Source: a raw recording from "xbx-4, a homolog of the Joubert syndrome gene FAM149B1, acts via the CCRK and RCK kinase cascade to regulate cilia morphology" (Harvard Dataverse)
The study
The authors film GFP-tagged XBX-4, the worm homolog of the Joubert syndrome protein FAM149B1, in sensory cilia of live wild-type worms and dyf-18 mutants (DYF-18 is the worm CCRK kinase). The deposit holds movies of amphid, phasmid and AWA cilia, with kymographs and particle velocity measurements.

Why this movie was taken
It is one of many recordings collected to examine XBX-4 movement in cilia. All were deposited, whether or not used for kymographs; which group this one belongs to is not stated. It shows the head of a dyf-18 mutant, imaged at the amphid cilia. Grey is XBX-4::GFP, expressed from the xbx-4 promoter (promoter and tag order inferred from the file name); dendrites and tissue autofluorescence may also appear. Single plane, one channel, 0.133 µm per pixel (field about 68 µm wide). 234 frames, 0.302 s apart, 0 to 70.4 s; each is the mean of 3 raw frames, so very fast motion is blurred. No stimulus is recorded; age, immobilisation and orientation are unknown. Contrast is fixed with gamma 0.5, no bleach correction; the brightest spots may clip. The stack was probably motion-aligned, so shifting black edges and whole-image jumps or rotations may be artefacts.

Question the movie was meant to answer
Where is XBX-4::GFP in the amphid cilia of a dyf-18 mutant, and does any of it move along them?

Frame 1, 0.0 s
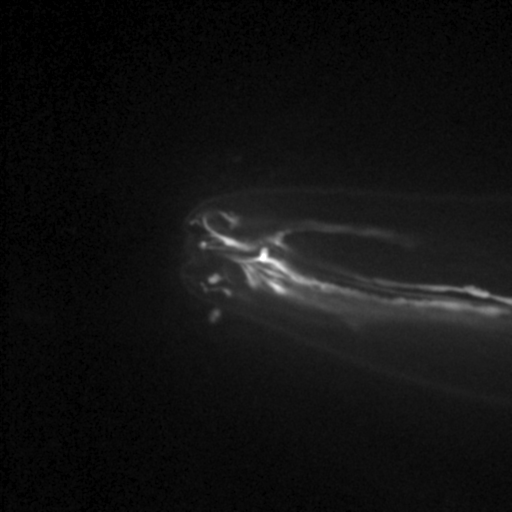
The amphids are paired sense organs in the *C. elegans* head. Their neurons send dendrites to the nose, and most end in cilia that reach the environment through a glia-lined channel. In wild-type cilia, two kinesin-2 motors carry intraflagellar transport (IFT) trains outward at about 0.7 µm/s along the middle segments and faster distally (PMC2268012), and dynein returns them. DYF-18, a CCRK-family kinase, helps regulate this traffic and restricts cilium length (PMC9391949). The movie asks where XBX-4::GFP sits without DYF-18, and whether it still moves. At IFT speeds, a particle would advance a few tenths of a micrometre per frame.

In this mutant, XBX-4::GFP is plentiful in the head neurons. It fills long dendrites running toward the nose and a fan of tapering processes that converge forward. Their bases lie roughly 10 µm behind the nose tip and they are a few micrometres long, which suggests amphid cilia with brighter bases, though no marker separates cilium from dendrite tip. The brightest spot lies a few micrometres behind the point where the fan converges, at the front of the thickest strand, and may be a ciliary base or overlapping processes. The curved strand and puncta closer to the nose probably include cilia of other sensory neurons or bent amphid cilia. XBX-4 therefore appears to reach cilia without DYF-18, but one frame cannot show whether it is transported.

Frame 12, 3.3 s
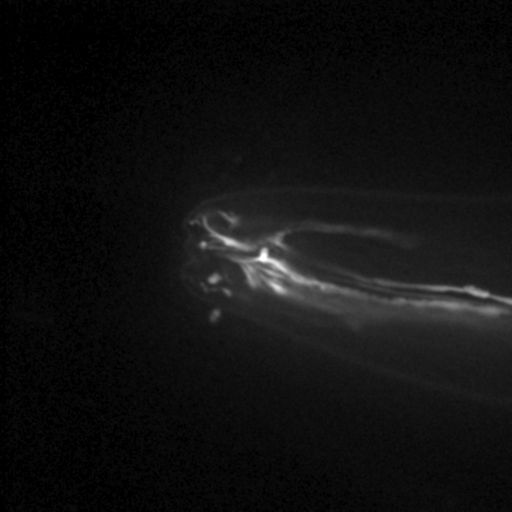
Most of the XBX-4::GFP behaves as a standing pool over these three seconds: the dendrites, the fan of presumed amphid cilia and the bright spot behind their convergence keep the same shape and nearly the same brightness. Wild-type IFT at about 0.7 µm/s would carry a train roughly 2.3 µm in this time, about a third of a cilium's length, yet no distinct particle can be followed that far. The puncta near the nose also hold their places, so they are more likely local accumulations, or processes seen end-on, than cargo in transit.

A steady pattern does not mean that individual molecules are still. XBX-4 could diffuse or exchange between cilium and dendrite without altering the total, and weak or slow cargo could be hidden by the bright stationary signal and overlapping cilia. So the interval shows stable localisation without DYF-18 but is too short to demonstrate or exclude transport.

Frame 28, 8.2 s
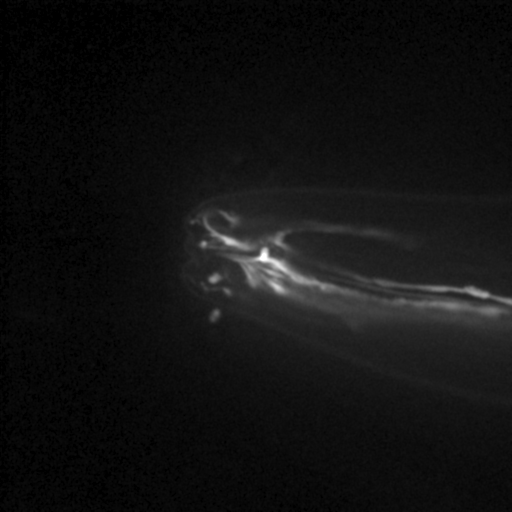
Faint amounts of XBX-4::GFP creep toward the tips of the presumed amphid cilia while most of the protein stays in place. Brightenings only a few per cent above the standing pool advance from base to tip at roughly 0.15 µm/s in the curved process near the nose and 0.3 µm/s in the fan, so each covers only about 1 µm in these five seconds. Nothing comparable favours one direction along the dendrites. No bright train keeps pace with wild-type IFT, which would have covered about 3.4 µm. The slow brightenings could be slowed trains or XBX-4 loosely coupled to them.

The neurons also begin to change focus. The lower presumed cilium and lower dendrite weaken by about 9%, while the outermost paired punctum and the upper dendrite gain a few per cent. Opposite changes in separate cells fit a head sinking or tilting slowly through the imaged plane better than XBX-4 redistribution. The bright bases and puncta keep their places, so they are held by binding, maintained by balanced delivery and removal, or simply thicker.

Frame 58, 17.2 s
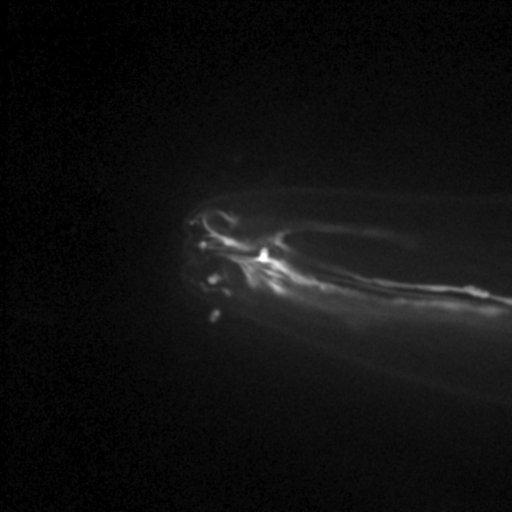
XBX-4::GFP continues to move slowly outward in the presumed amphid cilia against a much larger standing pool. In the curved process near the nose, one faint brightening started earlier keeps advancing to about 11 s and a second sets out at about 15 s, both at 0.15–0.25 µm/s. The fan cilia show the same base-to-tip bias, while the dendrites show no preferred direction. At such speeds XBX-4 would need half a minute or more to cross a cilium, whereas a 0.7 µm/s train would have travelled about 6 µm in these nine seconds, and no bright train does so.

The head keeps drifting gradually through the focal plane. The lower presumed cilium, lower dendrite and arched process each lose about 12%, while the outermost paired punctum gains about 12% and the upper dendrite also brightens. Bleaching would dim everything, and cargo could not shift signal between separate neurons, so these are not signs of net XBX-4 transfer. A constant position for the bright bases cannot distinguish retention from balanced delivery and return.

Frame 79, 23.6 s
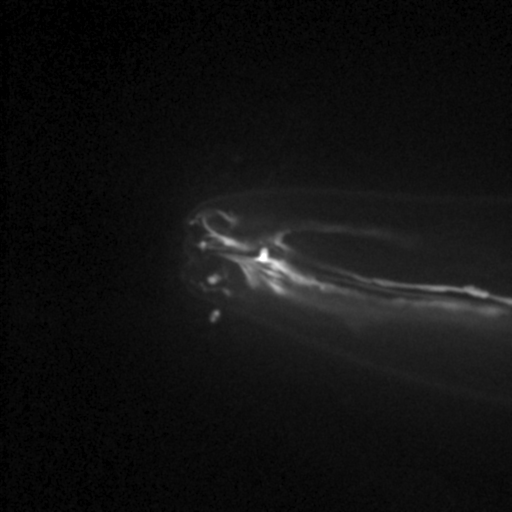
Slow outward movement of XBX-4::GFP becomes easier to follow in individual presumed cilia. A faint brightening leaves the base region of the lower cilium at about 20 s and advances at roughly 0.3 µm/s, another proceeds along the curved process at about 0.2 µm/s, and a third creeps along the rearmost-pointing member of the fan at 0.1–0.15 µm/s. Each rises only a few per cent above the local pool. All run from base toward tip, and no matching return stream stands out. Their speeds are well below the roughly 0.7 µm/s of wild-type middle-segment trains in other work (PMC2268012), so they may be slowed trains, or XBX-4 may only partly engage with IFT.

The bright sites stay in place and no large cargo leaves them. The nose stays in register, but the focal drift continues: the lower cilium weakens by about 10% and the outermost punctum brightens by about 8%, opposite changes that do not report delivery or loss.

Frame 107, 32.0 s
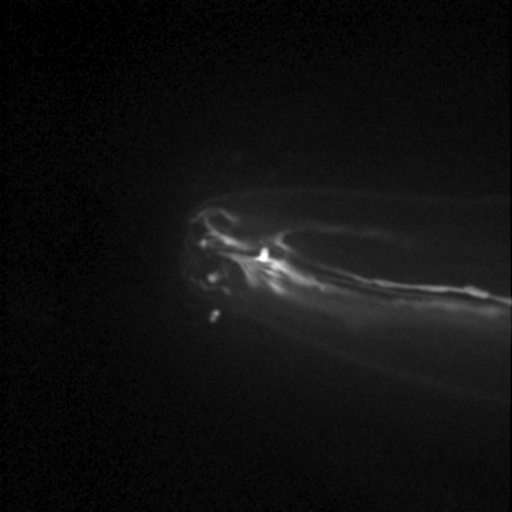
XBX-4::GFP keeps moving slowly outward in several presumed cilia. The brightening that left the lower cilium's base advances about another micrometre by 27 s, others move along the curved process and a central fan cilium at about 0.1–0.2 µm/s, and each stays a few per cent above the standing pool. The repeated base-to-tip direction in processes pointing different ways argues against head drift as the cause. No return stream is clear, and diffusion or trains too faint to resolve could carry XBX-4 back.

The head continues its focal drift, with the lower cilium and lower dendrite down by about 13% and the outermost punctum up by about 13%. In the last 0.3 s the head also starts to rotate: the curved process and nearby puncta shift about 0.1–0.15 µm together, which is tissue movement, probably muscular, rather than XBX-4 travelling within them. The persistent pool shows that DYF-18 is not needed to hold this distribution over half a minute, and faint outward movement persists without it.

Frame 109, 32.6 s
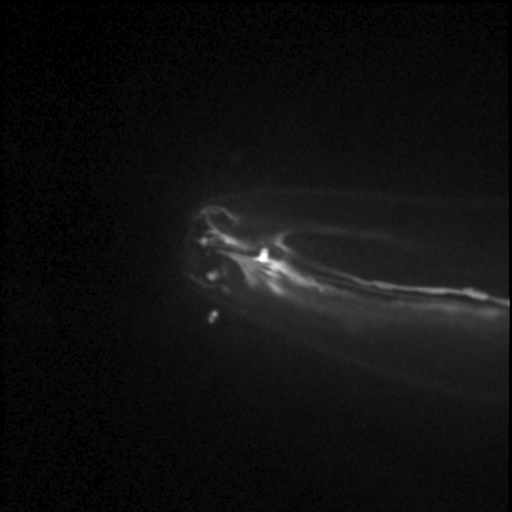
The head turns slightly, carrying the neurons with it, while XBX-4::GFP stays in the same compartments. Over these 0.6 s it rotates from about a third of a degree to nearly one degree from its earlier posture. The bright spot and presumed amphid cilia near the centre of that turn hardly move, the curved process and puncta near the nose shift 0.1–0.2 µm one way, and the dendrites behind shift by up to a few tenths of a micrometre the other way. Opposite displacement of the two ends fits a turn of the head rather than XBX-4 accumulations moving at once. The paired nose puncta also soften, so some tissue is leaving focus.

The thickened stretches along the brightest dendrite keep their spacing, so they are more likely varicosities or overlapping dendrites than cargo. An IFT train would advance about 0.4 µm here, and XBX-4 creeping at 0.1–0.3 µm/s less than 0.2 µm. The turn is as large as either, so this interval says nothing reliable about transport.

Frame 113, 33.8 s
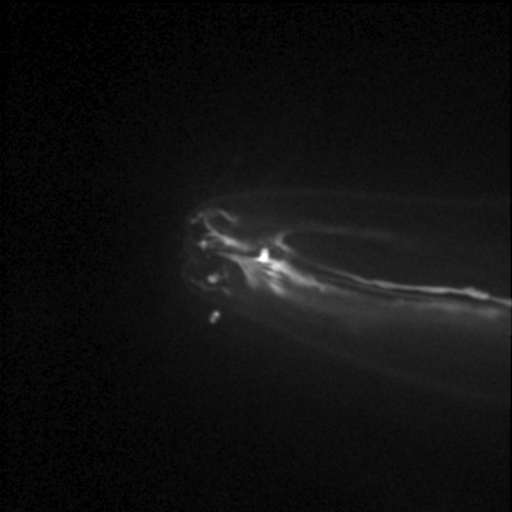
The head turns back toward its earlier posture while the sensory neurons keep XBX-4::GFP in the same compartments. The turn peaks at about 32.9 s at nearly one degree, then roughly halves by 33.8 s, so the curved process and nose puncta return by about 0.2 µm, mostly in the second half, to within 0.1 µm of where they were before the turn. The dendrites swing back in the opposite sense, and the presumed amphid cilia near the centre barely move. The outermost paired punctum also returns, by a somewhat different path, which suggests a little bending or tilting as well. This quick out-and-back movement fits muscle activity in an incompletely immobilised head. IFT cargo would advance along a process rather than carry the whole process sideways and back.

A 0.7 µm/s train would cover about 0.8 µm here, yet none can be followed along the steadier fan cilia. Movement at 0.1–0.3 µm/s would be too small to separate from the turn, so this interval cannot test slow XBX-4 transport.

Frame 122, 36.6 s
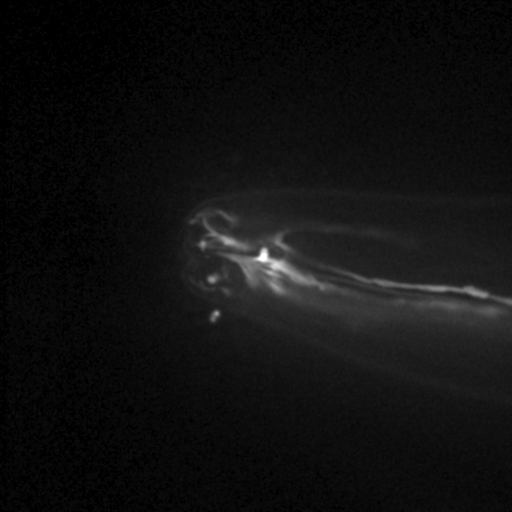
The head finishes returning from its brief turn, and the sensory neurons keep XBX-4::GFP where it was. The remaining half-degree of rotation falls to under a fifth of a degree over these 2.8 s, leaving the nose processes and dendrites within about 0.1 µm of their original places. The complete recovery fits a transient muscle movement rather than lasting displacement of any XBX-4. The lower presumed cilium weakens by another 5%, so the slow focal drift continues underneath.

The dendrites offer a separate check. In other *C. elegans* work, ciliary membrane proteins travel actively along dendrites toward the cilium (PMC9300729). The thickened stretches of the brightest dendrite keep their spacing and shape, supporting the idea that they are varicosities, overlapping dendrites or stationary XBX-4 accumulations. Smaller cargo could still pass through unseen. A faint brightening in one fan cilium creeps a few tenths of a micrometre toward the tip, but the settling tissue makes this a weak test of transport.

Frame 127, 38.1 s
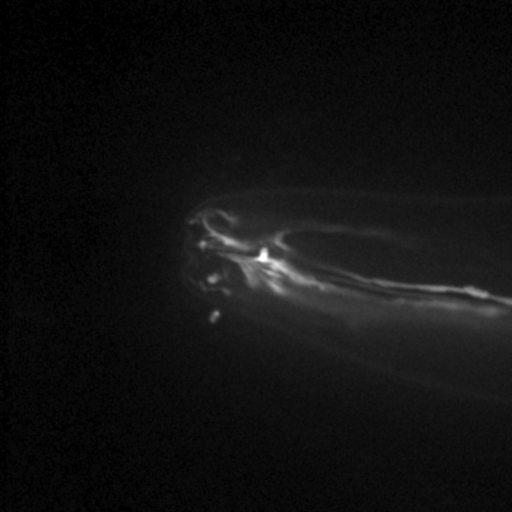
The head abruptly shifts a little in depth at the end of this interval, so different XBX-4::GFP-filled neurons come into focus. In the last half-second the lower presumed cilium brightens by about 15% and the lower dendrite by a similar amount, the base of the curved process by about 10%, while the outermost paired punctum and the upper dendrite dim by about 12%. The bright spot behind the fan hardly changes, and no process moves sideways. Changes this fast and opposite in sign in separate neurons cannot be XBX-4 delivery: a train at 0.7 µm/s would travel only about 0.3 µm in that time.

The shift partly undoes the slow focal drift of the preceding half-minute, which supports the reading that brightness has been following depth rather than XBX-4 content. At 0.1–0.3 µm/s, slow cargo would advance at most about 0.5 µm here and cannot be separated from the change of focus, while no bright train at 0.7 µm/s is seen.

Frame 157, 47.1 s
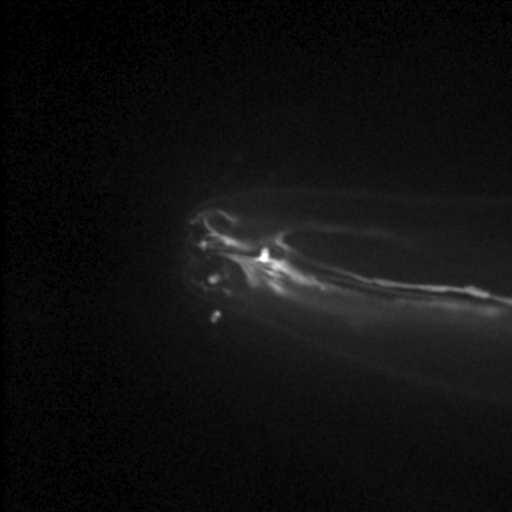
The sensory neurons hold their bright XBX-4::GFP sites in place through nine more seconds while the head resumes its slow drift in depth. The lower presumed cilium and lower dendrite lose about 11%, and the outermost paired punctum gains about 10%, with a small further focal jolt at about 44 s. These opposite changes again do not report XBX-4 moving between neurons.

Against that background, a faint brightening in one of the fan cilia advances nearly 0.7 µm toward the tip by about 41 s, at roughly 0.2 µm/s. The base-to-tip preference is weaker than in the first half-minute, and in the central fan cilium forward and backward movement cannot be told apart, partly because the jolt disturbs brightness along each process. The bright bases, dendritic thickenings and bright spot have not shifted, so they are better explained as thick or overlapping processes, or anchored XBX-4, than as slow cargo. The moving fraction is therefore small beside the pool, and any regular return traffic remains unresolved.

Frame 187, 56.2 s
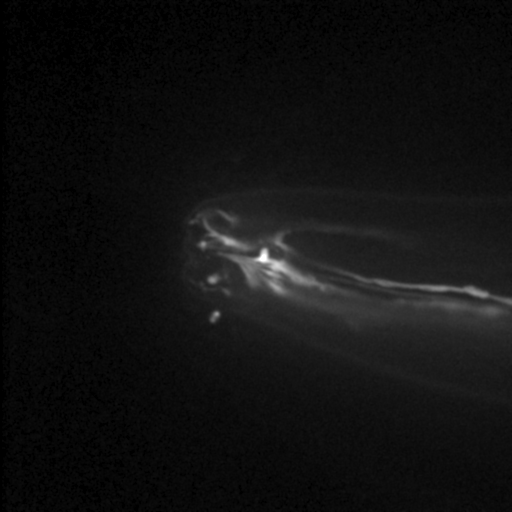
A distinct slow movement of XBX-4::GFP runs along the lower presumed amphid cilium. From about 47.5 s a faint brightening, at most about 7% above the standing pool, leaves the base region and advances about 1.6 µm toward the tip by the end of the interval, at 0.2 µm/s. Similar but fainter movement occurs in neighbouring fan cilia. It keeps the same pace through an abrupt focal shift at 51.6 s, when the lower cilium brightens by 14% and the outermost paired punctum dims by 11%, so the moving brightening is not simply the focal plane sweeping along a tilted process. The head also turns briefly at about 55.5 s, displacing the dendrites by some 0.3 µm, then returns.

The speed is well below that of wild-type middle-segment trains in other work (PMC2268012). It could be slowed IFT or XBX-4 that engages with trains only intermittently. The bright pool is stable in the mutant, but CCRK-pathway loss alters cilium length (PMC9391949), so whether pool and speed are normal needs matched wild-type animals.

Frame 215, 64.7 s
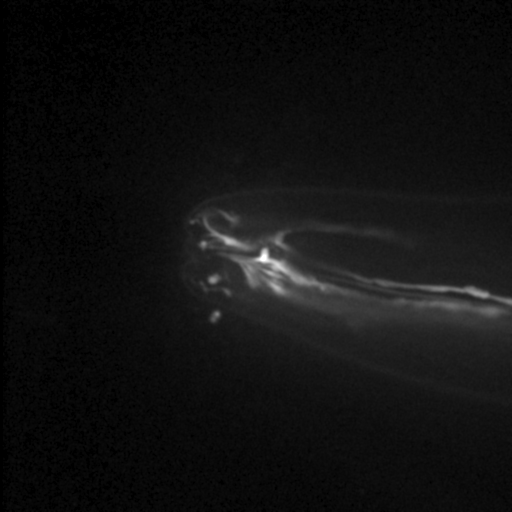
The XBX-4::GFP brightening in the lower presumed amphid cilium continues outward by about another micrometre until about 61 s, still at 0.2 µm/s, before fading into the pool toward the tip. This slow base-to-tip movement lasts more than ten seconds in all and shows that some XBX-4 moves in these cilia without DYF-18.

The head then shifts or tilts in depth from about 63.4 s. In the last 1.5 s, the arched process, the lower dendrite and the lower presumed cilium become clearer by roughly 16–36%, while the upper dendrite and the outermost paired punctum dim by about a fifth to a quarter. Fresh XBX-4 is a poor explanation for this second change. The arched process spans some 15 µm, whereas cargo moving at 1 µm/s would cover only about 1.5 µm in that time, and no front advances along it. Separate neurons changing together in opposite directions fit tissue moving through the focal plane, so this brightening should not be read as delivery.

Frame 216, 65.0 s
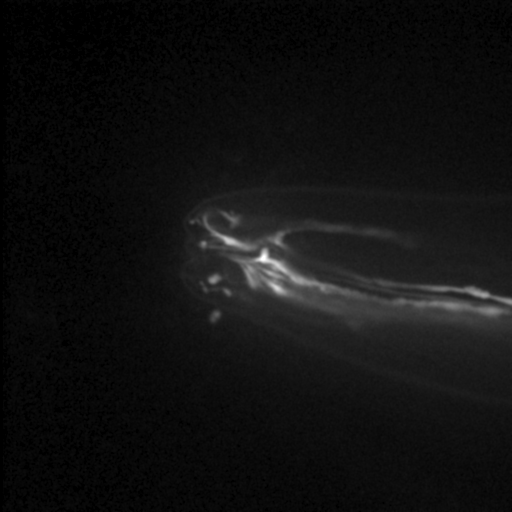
The head's shift in depth speeds up within this 0.3 s, and XBX-4::GFP stays in the same compartments. The arched process becomes clearer toward its far end, the lower presumed amphid cilium and the lower dendrite each brighten by more than a quarter, and a faint patch beneath the dendrites sharpens. At the same time the bright spot behind the fan dims by about a tenth, and the forward stretch of the upper dendrite and the outermost punctum near the nose by about a fifth or more.

These opposite changes in separate processes within a single frame step strengthen the focal reading from 64.7 s: some processes are entering the imaged plane as others leave it. XBX-4 redistribution fits poorly, because cargo at 0.7–1 µm/s would advance only 0.2–0.3 µm, and the slow XBX-4 seen earlier less than 0.1 µm, whereas the arched process clears over several micrometres. The brightening cilium therefore cannot be taken as an arriving train, and brightness here is less reliable for judging transport.

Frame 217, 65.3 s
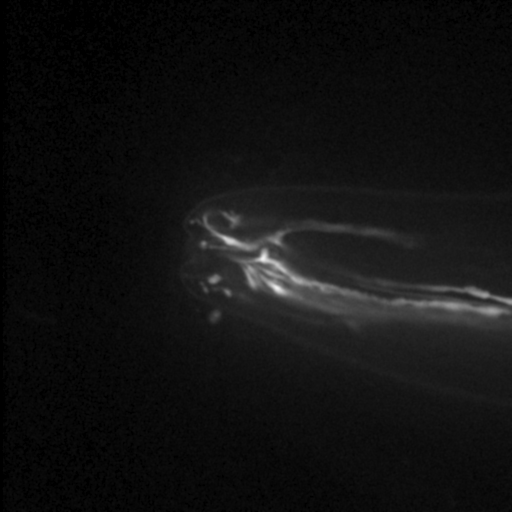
The head keeps shifting in depth at nearly the same rate for another 0.3 s, and the XBX-4::GFP-filled processes again change in opposite directions. The dendrite on the side of the arched process fades by up to about a quarter along its forward stretch, the bright spot behind the fan loses 16%, and the outermost nose punctum dims further. Meanwhile the lower dendrite and the lower presumed amphid cilium each brighten by more than a fifth, the arched process by a similar amount, and the patch beneath the dendrites gains definition.

The fading dendrite is informative: its loss spans several micrometres at once, whereas cargo at 1 µm/s would move only 0.3 µm, so XBX-4 is unlikely to have drained from it. More likely the dendrites lie at different depths and are crossing the focal plane in turn. The bright stretch of the lower cilium brightens without advancing, which fits the same shift better than a passing train. The bright spot's dimming likewise need not mean loss of XBX-4. No transport can be judged over this one moving frame.

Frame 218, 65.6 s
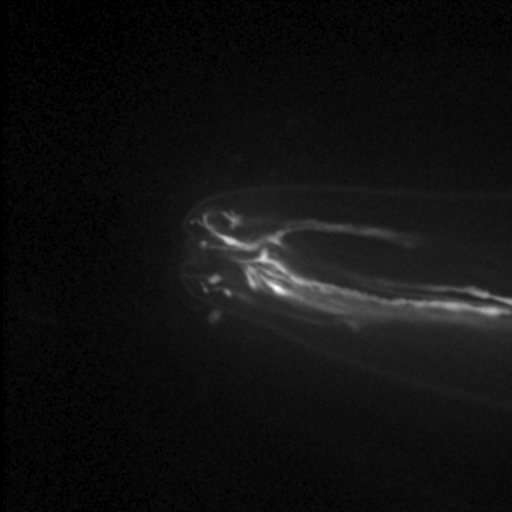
The head continues the same depth shift for another 0.3 s, only slightly more gently, and XBX-4::GFP keeps its distribution. The arched process, the lower dendrite and the lower presumed cilium brighten by another 13–15%, while the bright spot behind the fan dims by 17%, and the dendrite nearer the arched process and the outermost nose punctum fade further. Each trend carries on from 65.0–65.3 s in the same direction, as expected of tissue moving steadily through the imaged plane rather than XBX-4 moving between neurons.

The arched process now runs visibly into the base of the curved process near the nose, so the two could be a dendrite and cilium of one neuron, or closely apposed neurons. A faint strand also runs forward from the patch beneath the dendrites, so the patch may belong to a deeper process, though autofluorescent tissue is possible. The bright stretch of the lower cilium stays in place. A 0.7 µm/s train would have moved about 0.4 µm since 65.0 s, so this stretch is more likely a thick base coming into focus than cargo.

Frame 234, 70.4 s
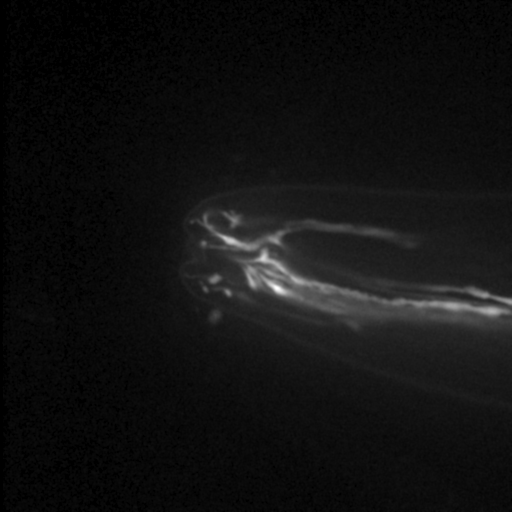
The head completes its depth shift in the first half-second and then stays near its new position, with XBX-4::GFP in the same compartments. The bright spot behind the fan dims a little more and the lower dendrite brightens a little before both level off; a later in-plane wobble at about 67–68 s reaches only 0.1 µm. The arched process stays clear toward its far end and the neighbouring dendrite stays faint along its forward stretch, as expected of tissue that moved in depth and settled.

The bright stretch of the lower presumed amphid cilium has not moved, though even cargo at 0.2 µm/s would have covered about 1 µm. This strengthens the reading that it is a fixed feature, such as a thick base or a local XBX-4 accumulation.

Over 70 s, then, the dyf-18 mutant keeps XBX-4 in dendrites and presumed amphid cilia, so DYF-18 is not strictly required for it to be there. A small fraction also moved slowly from base to tip in several cilia before the shift, at roughly 0.1–0.35 µm/s. DYF-18 is therefore not strictly required for XBX-4 movement either, though return traffic and normal speed remain unresolved.

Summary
Amphid neurons send dendrites to the nose, where IFT carries proteins in and out of their cilia; DYF-18 helps regulate this traffic. In this dyf-18 mutant, XBX-4::GFP occupies dendrites, a fan of presumed amphid cilia with brighter bases, and puncta and a hooked process near the nose from 0 to 70.4 s. Most of it is a standing pool. On top of that pool, faint brightenings of a few per cent crept from base to tip in the fan cilia and the hooked process at roughly 0.1–0.35 µm/s. The clearest ran along the lower cilium from about 47.5 to 61 s at 0.2 µm/s.

The head moved in two ways. It turned by nearly one degree at 32–33 s and had largely returned by 34–36 s, with a briefer turn at about 55.5 s. It also drifted in depth: over the first 36 s the lower cilium, lower dendrite and arched process weakened while the upper dendrite and outermost punctum brightened. Partial reversals came at about 38 and 51.6 s, and a large one at 63.4–66 s. Opposite changes in separate neurons rule out bleaching or XBX-4 transfer as the main cause. The bright spot, just behind where the fan converges, dims by about 40% in the last shift, so its brightness is partly focal.

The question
The location is fairly clear: XBX-4::GFP is in dendrites and in processes positioned and shaped like amphid cilia, best seen at 0.0 and 70.4 s. Without a ciliary marker, the base, transition zone and axoneme cannot be assigned.

Some of it moves. The slow movement is strongly biased from base toward tip in five processes pointing different ways, is absent from the background, shows no clear preferred direction in the dendrites, and in the lower cilium continues through a focal jump, so neither drift nor focus explains it easily. It is slower than the 0.74 µm/s reported for an IFT protein in wild-type middle segments (PMC2268012). Regular trains at 0.7 µm/s with about a tenth of the local signal would have stood out; fainter ones might not. Return movement was not clear. Wild-type recordings from the same set gave only weak forward movement, near 0.2–0.3 µm/s in one and 0.5 µm/s in another, so this movie cannot show that losing DYF-18 slows XBX-4.

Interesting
1. The slow outward movement could be slowed IFT or XBX-4 that rides trains only intermittently. Confidence that something moves outward is fairly high; confidence in the carrier is low. A weaker forward bias, near 0.3 µm/s, appears in one fan cilium of a second dyf-18 animal. Dual-colour kymographs with an IFT protein, in mutant and wild type, would decide.

2. The hooked process near the nose follows a path of roughly 10 µm or more, and at 70.4 s its base joins the arched process, which may be its dendrite. It could be an elongated or misrouted amphid cilium, since loss of DYF-18 lengthens cilia in other work (PMC9391949), another neuron's normal ending, or two crossing processes. Confidence is low. Single-neuron markers and z-stacks would test this.

3. XBX-4 is abundant in dendrites as well as cilia, and also fills dendrites in wild-type recordings from the same set, so a dendritic pool is not specific to the mutant. Overexpression or a normal pool could explain it; endogenous tagging would separate these.

4. The lower cilium's bright stretch lies in the same place at 0.0 and 70.4 s, despite fading between. It is probably a thick base or lasting XBX-4 accumulation, distinct from the faint brightenings that pass beyond it. Co-labelling with transition-zone and membrane markers would distinguish enrichment from thickness.

